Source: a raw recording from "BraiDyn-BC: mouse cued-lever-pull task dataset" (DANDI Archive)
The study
An open collection linking cortex-wide calcium imaging to behaviour while 25 water-restricted, head-fixed mice learned, over 15 sessions, to pull a lever with the right forelimb within 1 s of a tone and hold it for water.

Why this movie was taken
One of many recordings, not chosen for its content; it may be uneventful. Awake female VG1-GC#52 (VGluT1-Cre::Ai162, 116 days), training day 6. GCaMP6s in excitatory neurons reports population calcium, not single cells, through the intact skull. Olfactory bulbs top, visual cortex bottom, left hemisphere left. Left panel: blue-excited fluorescence, fixed contrast. Right panel: blue minus violet dF/F against each pixel's 25th percentile in this clip, -6.5% (black) to +19.2% (white); some vessel signal may remain. 0-59.4 s, 199 frames, about 0.3 s each (9 raw frames averaged), so faster events blur. Spatial scale not recorded. Tones with successful pulls: 3.9, 50.0, 58.2 s (water 4.2, 50.7, 58.5 s); missed tones: 25.1, 30.8 s. Other pulls: brief ones between 6.9 and 20.3 s, many from 33.5 to 45.4 s, several from 51.3 to 54.0 s. Licks occur throughout, longest 4.2-6.1 and 50.3-54.0 s. Load-sensor movement is highest about 34-46 s.

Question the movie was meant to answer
How does activity across the dorsal cortex vary over time and area, and does it relate to tones, pulls, licking, water or body movement?

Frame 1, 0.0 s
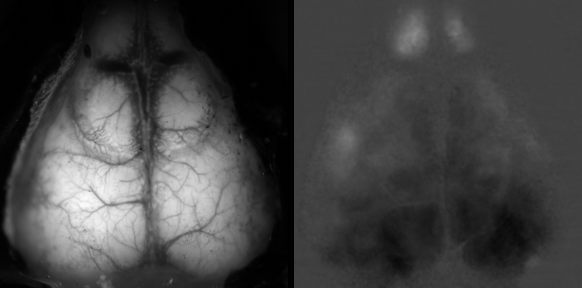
The excitatory neurons of this mouse's dorsal cortex and olfactory bulbs carry GCaMP6s, which brightens as calcium enters active cells, so each patch reports the pooled firing and synaptic input of many neurons, slowed by the indicator. Frontal motor areas plan and drive the forelimb and tongue, the somatosensory cortex behind and lateral to them receives touch and limb feedback, retrosplenial cortex flanks the midline, and visual cortex lies at the back. Callosal links and shared arousal signals usually make the hemispheres fluctuate together. The recording asks how these areas engage as a mouse in early-to-middle training links a tone to a right-forelimb pull, controlled mainly by the left motor cortex, and then to water.

Now, about 4 s before the first tone, activity is uneven. Both olfactory bulbs are raised, perhaps as mitral and tufted cells follow sniffing, and a focal patch of left lateral cortex is active without an equal partner on the right, probably in face or mouth somatosensory cortex. Posterior cortex, including visual areas, sits below its own low reference level, most deeply on the right, consistent with a quiet state there. Faint vessel outlines show that blood-volume correction is incomplete, so some of this posterior dip could be haemodynamic.

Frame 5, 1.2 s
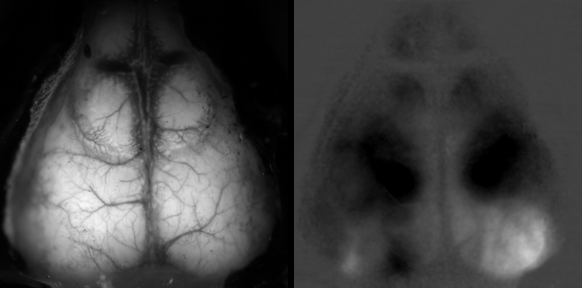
The posterior cortex switches from quiet to active within a few hundred milliseconds, with no tone or pull to drive it. Visual areas on both sides sink further until 0.6 s, then by 0.9 s retrosplenial cortex rises along the midline and right lateral visual cortex rebounds, becoming the strongest signal by 1.2 s. The left recovers only partly, with a small lateral focus beside a still-quiet medial patch, so the hemispheres are not matched. Such a rapid reversal favours synchronised neuronal firing over the slower blood-volume effect suggested earlier. It may be a spontaneous pause followed by a rebound, as in quiet wakefulness, though an unrecorded eye movement or visual input is possible.

Meanwhile, somatosensory cortex, probably its limb and trunk parts, falls deeply on both sides from 0.3 s onward and stays low, while the olfactory bulbs and left lateral patch fade. The fall probably reflects reduced firing plus slow GCaMP6s decay, so activity is redistributed across areas rather than rising everywhere.

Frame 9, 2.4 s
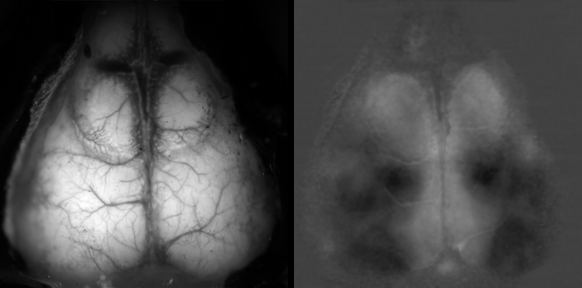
The cortex shifts from a posterior to a frontal and midline pattern of activity as the mouse makes a short bout of licks (2.3-2.7 s), about 1.5 s before the first tone. The right visual rebound has largely collapsed by 1.5 s, and by 1.8 s visual cortex on both sides is below reference. That fall is quick for GCaMP6s, so the neurons there probably stopped firing together, making the rebound a brief burst between two quiet phases.

Frontal motor cortex then activates in both hemispheres, starting anterolaterally in the frame that contains the first lick and filling most of the motor fields by 2.4 s, as the retrosplenial strip strengthens. With no tone, pull or water recorded, drive to the tongue and jaw is the likeliest reading; neurons in this mouth field fire around self-paced licks in other mice (PMC10255067). The 0.3 s averaging cannot say whether cortex or tongue led.

Somatosensory cortex climbs out of its trough mainly after 2.1 s, leaving small paired low spots, perhaps as mouth and body feedback restores drive. Vessels now stand out brightly, so some of the broad rise may be haemodynamic or motion-related.

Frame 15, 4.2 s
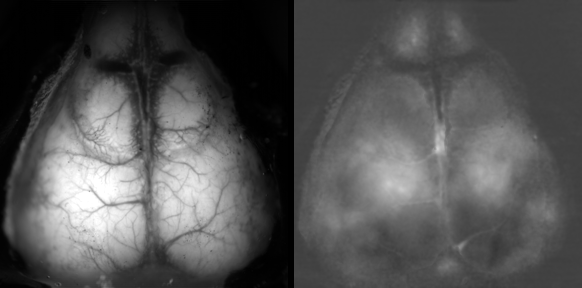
The cortex passes from a brief frontal burst through a lull into activation of limb somatosensory cortex that begins before the lever registers a pull at 4.2 s. Motor activity becomes more anterolateral at 2.7 s, reaching right lateral, probably face, cortex, then fades by 3.6 s with the short lick bout over, so it is not sustained preparation up to the tone. The olfactory bulbs rise from 3.0 s and stay active, possibly with renewed sniffing.

Left limb and trunk cortex brightens faintly at 3.6 s, then sharply on both sides at 3.9 s, the frame of the tone, and further at 4.2 s, left more than right. Feedback from the recorded pull cannot explain a rise that starts before it; bracing, reaching or gripping the lever is more likely, perhaps with the tone adding to it, and the left bias fits use of the right paw. Pull, licks and water all begin at 4.2 s and merge here. Posterolateral cortex also rises, perhaps including an auditory response, while medial visual cortex stays low. The bright midline sinus at 4.2 s is probably motion or blood signal; frontal cortex recovers only modestly as licking begins.

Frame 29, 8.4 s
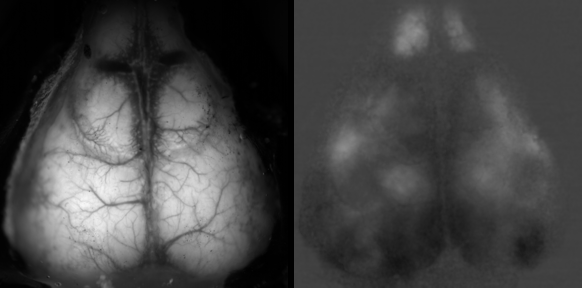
Water, sustained licking (4.2-6.1 s) and a held lever (4.2-6.0 s) recruit much of the dorsal cortex, and the activity then contracts to sensory patches. By 4.8 s both frontal motor fields are strongly active, consistent with tongue and jaw control plus reward-related arousal. Left visual cortex also rises while right medial visual cortex stays low, so the response is not simply global. The left lateral patch peaks at 5.7 s, late in the lick bout, which strengthens its reading as mouth or face cortex.

The olfactory bulbs do the opposite: they fall below reference during licking, most deeply at 5.7 s, and are bright again by 6.9 s. Drinking may have altered sniffing, though motion or imperfect blood correction could contribute.

After licking ends and the lever is released, frontal activity fades while limb cortex stays active, through one more brief pull with licks at 6.9-7.1 s. Limb activity is stronger on the right from 6.6 to 7.5 s, which right-forelimb feedback alone would not predict; posture or other limbs probably contribute. By 8.4 s left limb and bilateral anterolateral activity remains, weakened, while visual cortex returns to a quiet state.

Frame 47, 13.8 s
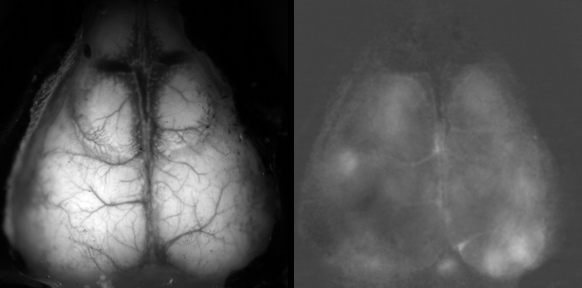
The cortex alternates between focal posterior activity and broad, largely bilateral activation, and both broad activations coincide with a short pull accompanied by licks (10.0-10.5 and 13.5-14.0 s). Just before each, right visual cortex rebounds while limb cortex is low: at 9.3-9.6 s, and again at 13.5 s. Left visual cortex is strongest at 11.1 s. Both sides then fall, to their deepest from 12.3 to 12.9 s in left visual and right lateral visual cortex, before recovering by 13.8 s, when the right dominates. This repeats the earlier pause and rebound, and the changing side suggests local synchrony of firing rather than a shared visual response.

Frontal motor cortex rises on both sides at 10.2 and 13.8 s, and limb cortex rises with it each time, to a higher level at 10.2 s. Pull and licks start together, so forelimb, mouth and arousal signals cannot be told apart here. Without water the frontal rise reaches only 3-4%, against about 9% during drinking, so the 4.8 s response was not specific to reward but was larger with it. The bulbs are raised at 11.1 and 12.0 s but not during either broad rise, perhaps reflecting altered sniffing; bright vessels then mean blood or motion signals may add to those rises.

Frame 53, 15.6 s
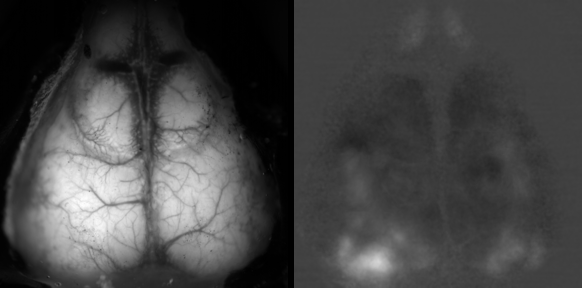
The broad activation drains out of frontal motor cortex after the pull and licks stop at 14.0 s, and gives way to a pattern of olfactory and visual activity. At 14.1 s both motor fields remain active anterolaterally although the vessel signal has vanished, so that rise was at least partly neuronal. It fades by 15.0 s, and much of the motor and somatosensory cortex is below reference at 15.6 s, probably as movement drive and feedback end and calcium clears.

The left lateral patch gains a partner in right lateral cortex, clearest at 14.4-14.7 s as the left dims. The pair probably marks face or mouth cortex still clearing after the licks, with staggered input or callosal coupling possible.

The olfactory bulbs, low through the licks and at 14.1 s, rise sharply by 14.7 s, as they did after drinking, perhaps with renewed sniffing once the mouth is still. Visual dominance passes from right to left: left visual cortex dips at 14.7 s, then is strong at 15.3-15.6 s while the rest of the cortex quiets, again favouring local synchrony over global arousal.

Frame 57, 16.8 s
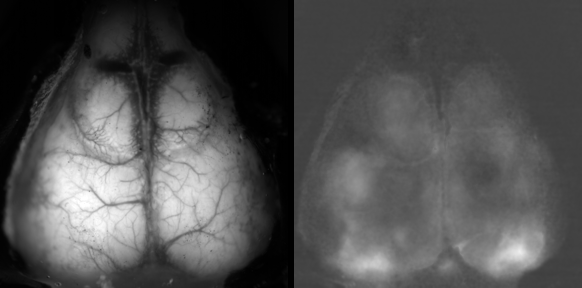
Visual cortex becomes active on both sides while limb somatosensory cortex falls quiet, then activity spreads forward as the mouse pulls and licks from 16.7 s. The left visual area stays strong as the right joins at 15.9 s and becomes the stronger by 16.8 s, so this time dominance passes between hemispheres without either side going silent.

Paired limb and trunk fields sink progressively until 16.5 s, deepest on the right, as retrosplenial cortex rises. This resembles the opening seconds, and probably reflects reduced movement feedback or local withdrawal of firing. A left lateral focus strengthens well beyond its right partner; it lies further back than the patch seen during drinking, so whisker cortex is a better guess than mouth.

Medial motor cortex begins recovering by 16.5 s, and by 16.8 s broader motor fields rise and the limb troughs largely fill. The pull and licks that start in the 16.5 s frame are the likely drivers, but sharp vessel and skull edges indicate that motion adds to the final rise. The olfactory bulbs already drop at 15.9 s, before any lick and while frontal cortex is still quiet, so neither licking nor frontal activity starts that drop.

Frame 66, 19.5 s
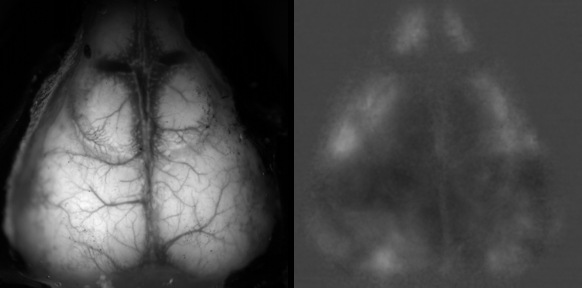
The cortex sustains its broad activation through a pull and lick bout lasting until 17.8 s, then quiets medially, leaving an anterolateral, olfactory and weak visual pattern. By 17.4 s a focal patch in right anterolateral somatosensory cortex, probably forelimb or face, far exceeds its left counterpart. Right-forelimb feedback would favour the left, so left-limb bracing or facial movement is more likely. The patch and broad rise outlast the bright vessel signal, gone by 18.0 s, so neuronal activity probably contributes substantially.

Left visual cortex regains dominance and stays strong through 18.6 s. The olfactory bulbs climb from 17.7 s while cortex is still active and stay raised as it quiets, peaking about 1 s after the licks end; sniffing could follow its own rhythm.

Between 18.6 and 19.2 s medial motor, limb and retrosplenial signals collapse, about 1 s after pull and licks stop, probably as movement feedback ends and calcium clears. Paired anterolateral strips persist although no licks are recorded, so they may reflect mouth movements that miss the sensor. The left focus lies ahead of the lateral patch at 16.8 s, so earlier "left lateral patch" activity may span face, mouth and whisker areas.

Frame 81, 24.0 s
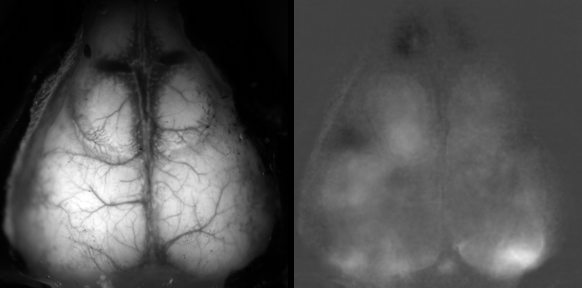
The face and forelimb sensorimotor network goes through one more active bout around a brief pull and licks (20.2-20.7 s), then drops into a deep lull that ends as licking resumes at 23.9 s. Paired anterolateral activity spreads across motor and somatosensory cortex by 21.0 s, sparing the midline. The anterolateral emphasis fits tongue and jaw control, with limb feedback and slow indicator decay adding to it. Frontal activity has largely faded by 21.6 s, leaving a left-biased limb focus, as expected for residual right-forelimb feedback, while the olfactory bulbs rise.

By 22.5 s both sensorimotor fields are below reference, probably as movement drive and feedback are withdrawn. Lateral somatosensory cortex is even lower at 23.4 s, when right visual cortex fires strongly. Left medial motor cortex is active from 23.1 s, before any lick, so it could take part in preparing movement. The right visual burst over a somatosensory trough repeats the opening pattern, favouring a recurring state over a chance coincidence.

By 24.0 s, with the licks, the troughs largely fill except in left lateral cortex, and the bulbs stay low. This rise precedes the 25.1 s tone, so it is not cue-driven; vessel edges suggest some motion or blood signal.

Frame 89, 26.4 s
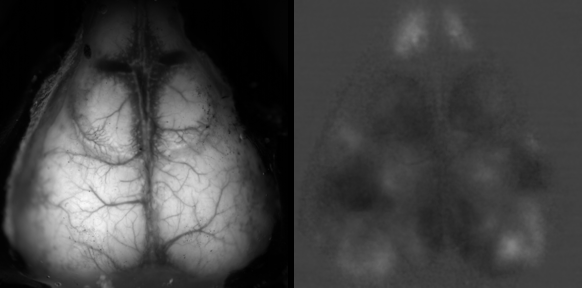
The limb and frontal sensorimotor network activates during a lick bout (23.9-25.0 s) that ends just before the missed tone, then shuts down within about a second. Activity in left medial motor cortex spreads into limb somatosensory cortex at 24.3 s, and by 24.9 s both limb fields are active, left more strongly. Limb and posterolateral cortex strengthen further at 25.2-25.5 s, after the licks stop, so the 25.1 s tone could have added to the rise but did not begin it.

With licks but no pull recorded, mouth and accompanying body movement are the likely drivers. Because a left-biased limb rise appears here without a pull, the similar rise in the first trial is weaker evidence for feedback from the pull itself. Frontal cortex reaches only about half its level during the first drink.

The olfactory bulbs switch from low to strongly raised by 24.9 s, as this bout ends, perhaps through sniffing. Frontal signals have faded by 26.1 s, as the response window closes, and limb signals by 26.4 s, when lateral somatosensory and retrosplenial cortex are low while visual patches persist, probably as movement feedback ends and calcium clears. Dark vessels at 25.5 s suggest some blood or motion contribution.

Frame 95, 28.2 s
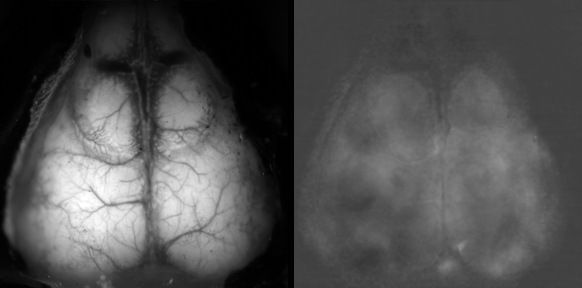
After the missed tone, the cortex sinks into a deep quiet state and then leaves it from the midline outward as the mouse licks (27.9-28.4 s), with no tone or recorded pull. Paired limb and trunk somatosensory fields reach their trough at 27.3-27.6 s, and left visual cortex falls from 27.0 s, probably as neurons stop firing together and calcium clears. Right lateral visual cortex stays active, splitting by 27.6 s into visual and more anterior lateral foci, while right medial motor cortex holds a small focus from 26.7 s. The olfactory bulbs fade, then drop below reference before the first lick.

Retrosplenial cortex then brightens abruptly on both sides in the 27.9 s frame, in which licking starts, and by 28.2 s activity reaches most motor and somatosensory cortex, leaving left lateral and visual patches low. This again follows a right visual burst over a somatosensory trough, and again ends in licking. Self-started licking, with the arousal and body movement that go with it, probably drives the exit; averaging hides whether retrosplenial cortex led it. Bright midline vessels suggest motion or blood inflates the rise.

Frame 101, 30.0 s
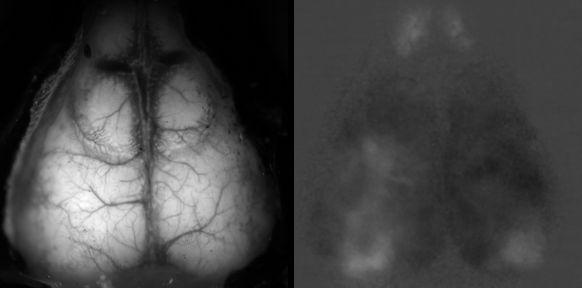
The sensorimotor network concentrates its broad activation into paired limb and anterolateral fields after the licks end at 28.4 s, then collapses about 1 s before the next tone. Retrosplenial cortex fades from 28.5 s as both limb fields sharpen, and by 29.1 s the right side is the stronger in frontal, forelimb and face cortex, while the more posterior limb focus is slightly stronger on the left. The bright midline vessels are gone by 28.5 s while this activity keeps growing, so neurons probably drive most of it, although dark vessels at 29.1 s show some residual blood or motion signal. With no recorded pull and a right-sided anterior bias, posture, left-limb or facial movement, or arousal following the licks are likelier sources than the trained forelimb.

The olfactory bulbs rise from 28.8 s, just after the licks, and outlast limb cortex, perhaps through sniffing.

Between 29.4 and 30.0 s most of the sensorimotor cortex falls below reference, deepest in right lateral somatosensory cortex, while left limb and bilateral visual patches persist. This repeats the shutdown around the missed tone without a new one; both follow the end of a lick bout by about 1.5 s, so that earlier shutdown need not reflect the missed trial.

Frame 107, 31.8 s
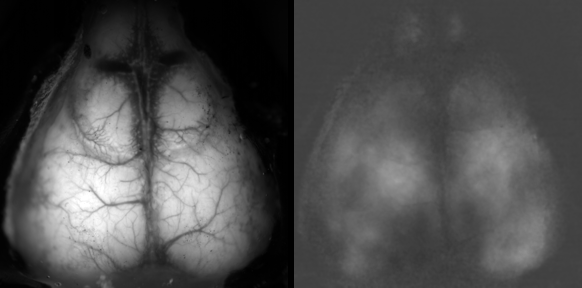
The second missed tone reaches the cortex in a somatosensory trough; the mouse answers with licks (31.1-31.4 s) rather than a pull, and the limb network activates only as the response window closes. Before the tone, right visual cortex strengthens from 30.3 s while its left counterpart fades, and paired somatosensory fields sink, deepest around 30.6-30.9 s on the right. This visual burst over a trough is the recurring sequence again, so the tone did not start it.

Frontal cortex climbs back to its reference by 30.9 s and rises above it at 31.2 s with the licks, when the troughs mostly fill. Left limb and lateral cortex lead at 31.5 s; by 31.8 s both limb fields are strong, with a compact left focus and a broader right field, while medial motor cortex is weaker. The tone may have prompted the licks, but a similar exit with licks at 27.9 s needed none. With no recorded pull, licking and accompanying body movement are plausible drivers.

The bulbs fall below reference by 30.9 s, before the first lick or within the same frame, and return with limb cortex at 31.8 s, perhaps through sniffing. Transient vessel brightness at 31.2 s suggests some blood or motion signal, but the limb activity outgrows it.

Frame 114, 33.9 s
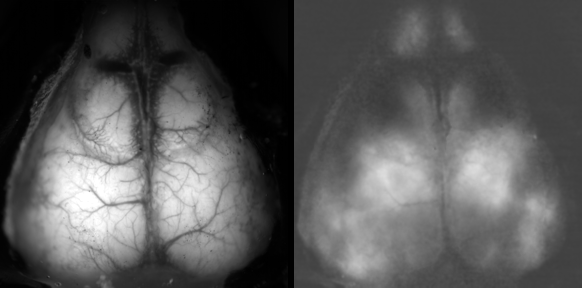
The limb network passes through a brief lull and then activates strongly on both sides as the long run of uncued pulls begins. The earlier limb activity holds to 32.1 s and weakens by 33.0 s, when both anterolateral motor fields drop well below reference. Limb cortex itself stays above its usual trough, so this pause differs from the recurring visual burst over a somatosensory trough.

Limb somatosensory cortex and a medial motor strip rise at 33.3 s, and the limb fields keep growing to 33.9 s. Pulls from 33.5 s and growing body movement probably supply touch and limb feedback, and the near-equal sides suggest whole-body effort rather than the right forelimb alone. Anterolateral cortex stays low, unlike during drinking, which fits little tongue or jaw drive. The bright midline sinus at 33.3 s suggests motion or blood signal, but it fades as limb activity grows.

Lateral visual patches persist throughout. The bulbs fade by 33.3 s and return at 33.9 s, lagging limb cortex this time.

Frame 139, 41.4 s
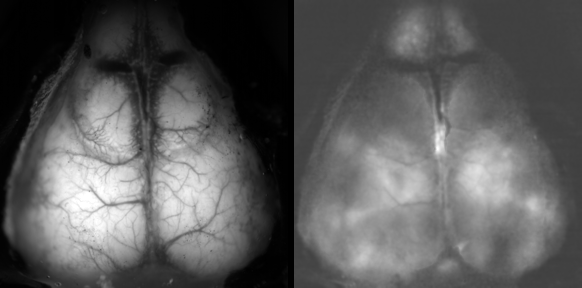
The limb network holds a prolonged active state on both sides, instead of collapsing within a second or two as in earlier bouts. Both limb fields peak at 34.5-34.8 s with posterolateral and visual cortex, then weaken by about a third but remain clearly active to 41.4 s. Repeated pulls and body movement two to three times the session average probably keep supplying limb and trunk feedback, with arousal adding to it; the weakening could reflect sensory adaptation or a changed movement. The near-equal sides again argue against right-forelimb feedback alone.

Anterolateral motor cortex stays low while a medial strip is modestly active, so vigorous movement need not recruit the frontal pattern seen during drinking. Its two rises, at 34.5 s and peaking at 40.8 s, each follow licks (34.2 and 40.3-40.7 s), which supports a mouth-related role. By 41.4 s a left lateral patch is also present. Right visual cortex falls from its peak, leaving a medial trough deepest around 39.6 s without dragging limb cortex down.

The bulbs stay raised, perhaps with sustained sniffing, except for a brief drop almost to reference at 40.8-41.1 s around the second lick bout. The midline sinus flares repeatedly from 33.3 s, pulsing between frames, which suggests motion with each movement more than slow blood change.

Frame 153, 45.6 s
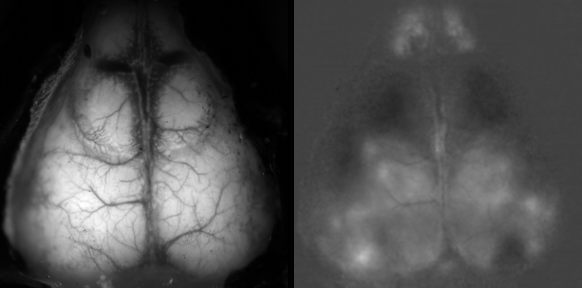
The limb network slowly winds down as the run of pulls ends, rather than collapsing as in earlier bouts. Both limb fields are strong at 42.0 s, the right dims first by 42.9-43.5 s, and both are weaker but still active at 45.6 s. The last pulls end at 45.4 s, but the decline starts while the load sensor still reads about 2.5 times the session average, so a changed kind of movement or adaptation is as likely as less feedback. The brief left bias fits right-forelimb feedback, but posture could also produce it.

Anterolateral motor and left lateral cortex are low at 42.0 s, rise by 42.9-43.5 s with a short lick bout (42.4-42.9 s), then sink deepest at 45.6 s, so limb activity again persists without frontal recruitment, which comes with licks. The bulbs do the reverse, falling nearly to reference at 43.2 s just after the licks and brightening sharply at 44.1 s, perhaps through alternating sniffing and mouth movement.

Left posterolateral cortex, possibly whisker or parietal, fires briefly at 44.1 s; left visual cortex is focal by 45.6 s beside a persistent right medial visual trough. The sinus signal almost vanishes at 44.1 s and returns at 44.4 s as the next pull begins, favouring motion over slow blood change.

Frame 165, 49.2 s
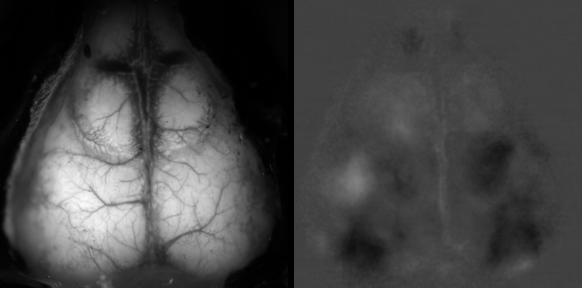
The limb network's long active state finally ends, and the cortex enters a posterior lull before the next tone. Both limb fields hold until 46.8 s, more than a second after the last pull, then fade through 47.4 s and fall below reference by 48.6 s, deepest on the right. Lingering calcium alone, suggested earlier, fits that plateau poorly; continued body movement or posture probably supplied feedback until about 46-47 s. Lateral somatosensory cortex drops first, on both sides at 47.4 s.

As limb cortex quiets, anterolateral motor cortex climbs out of its trough, left first, and stays modestly raised. The olfactory bulbs peak around 46.2-46.8 s and fall slightly below reference by 49.2 s, perhaps as sniffing subsides.

Left visual activity gives way to a deep trough, while the right trough widens around a brief posterior burst at 48.6 s. By 49.2 s a left lateral patch, probably face or whisker cortex, is strongly active without a right partner, and a weaker left medial motor focus appears. Both precede the 50.0 s tone, so neither is cue-driven.

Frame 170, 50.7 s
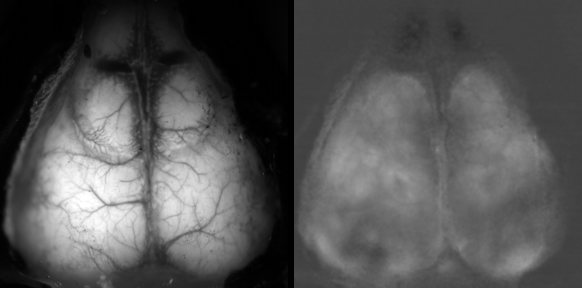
The cortex leaves its posterior lull only after the tone, switching within about 0.6 s to broad activation of both hemispheres. Before the 50.0 s tone the limb and visual troughs hold, so this rewarded trial lacks the limb rise that preceded the earlier tones at 3.9 and 25.1 s. At 50.1 s limb and motor cortex still barely respond; by 50.4 s activity spreads widely, and by 50.7 s motor, limb and lateral somatosensory fields are strong on both sides. The rise begins before water, so tone, pull and early licking (from 50.3 s) are the likelier drivers, though averaging cannot separate them. The midline sinus flares at 50.4 s, suggesting motion, but fades as cortical activity grows, so neurons probably drive most of it.

Posterior visual-edge activity, mainly right, was already strengthening before the tone, so it is not purely cue-driven. Left visual cortex recovers least. The left lateral patch merges into the wider activity, while the bulbs stay low, as during earlier drinking.

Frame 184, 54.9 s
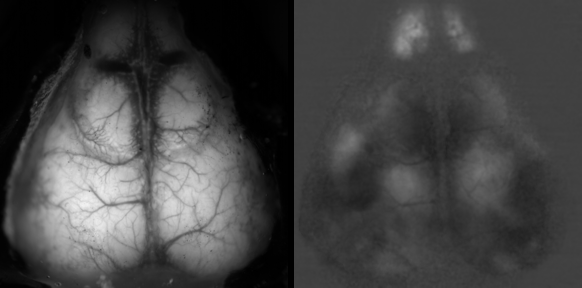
Drinking drives the strongest orofacial and frontal response yet, which then gives way to paired limb activity as licking and pulling end at 54.0 s. From 51.3 to 51.9 s both anterolateral motor fields and the left lateral patch are intensely active, consistent with tongue and jaw drive plus mouth feedback. The patch peaks 1.0-1.6 s after licking starts, close to its 1.5 s delay in the first drink; there it came late only because that bout was shorter. This supports its mouth-or-face reading. Left visual cortex surges, strongest near 51.9 s, without a matching right response.

Frontal activity falls quickly from 52.2 s although licking continues, so it is tied more to the start of drinking, or to vigour, than to every lick. Limb fields meanwhile sharpen on both sides. The left limb focus peaks at 54.0-54.3 s, just after the last pull, so lever release, posture or slow calcium decay may contribute. By 54.9 s limb activity wanes, and medial motor and lateral somatosensory cortex fall below reference.

The bulbs, already low before the first lick, fall further during licking, deepest at 52.5 s, then are bright by 54.3 s, just after it stops. This repeats the first drink and suggests that drinking deepens a low bulb state rather than starting it, perhaps through altered sniffing.

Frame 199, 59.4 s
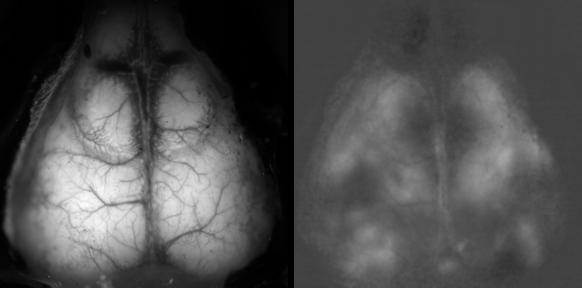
After drinking, the cortex falls into a widespread lull, then activates twice: first with a short lick bout (56.5-57.0 s), then around the rewarded pull. By 55.8 s nearly all dorsal cortex is below reference, deepest in right posterolateral and left visual cortex, while the olfactory bulbs stay bright. Shared drive probably drops out, although a delayed blood response to the preceding burst could deepen the trough.

Midline and right limb cortex begin recovering in the 56.4 s frame, in which licking starts, and motor and limb fields are active on both sides by 57.0 s with no tone, pull or water. Self-started licking and its body movement are therefore likely drivers. They weaken by 57.9 s, leaving a left posterolateral streak before the 58.2 s tone, when sensorimotor cortex is back near reference.

Pull, licks and water all come at 58.5 s. By 58.8 s anterolateral motor and right-biased limb cortex are active again, strengthening at 59.1 s, and left visual cortex joins by 59.4 s. The right bias again argues against right-forelimb feedback alone. The bulbs dip only slightly during the unrewarded licks but fall from strongly raised to just below reference by 59.4 s, less than 1 s after pull, licks and water begin together, so none of these can be singled out. The sinus flare at 58.8 s suggests some motion.

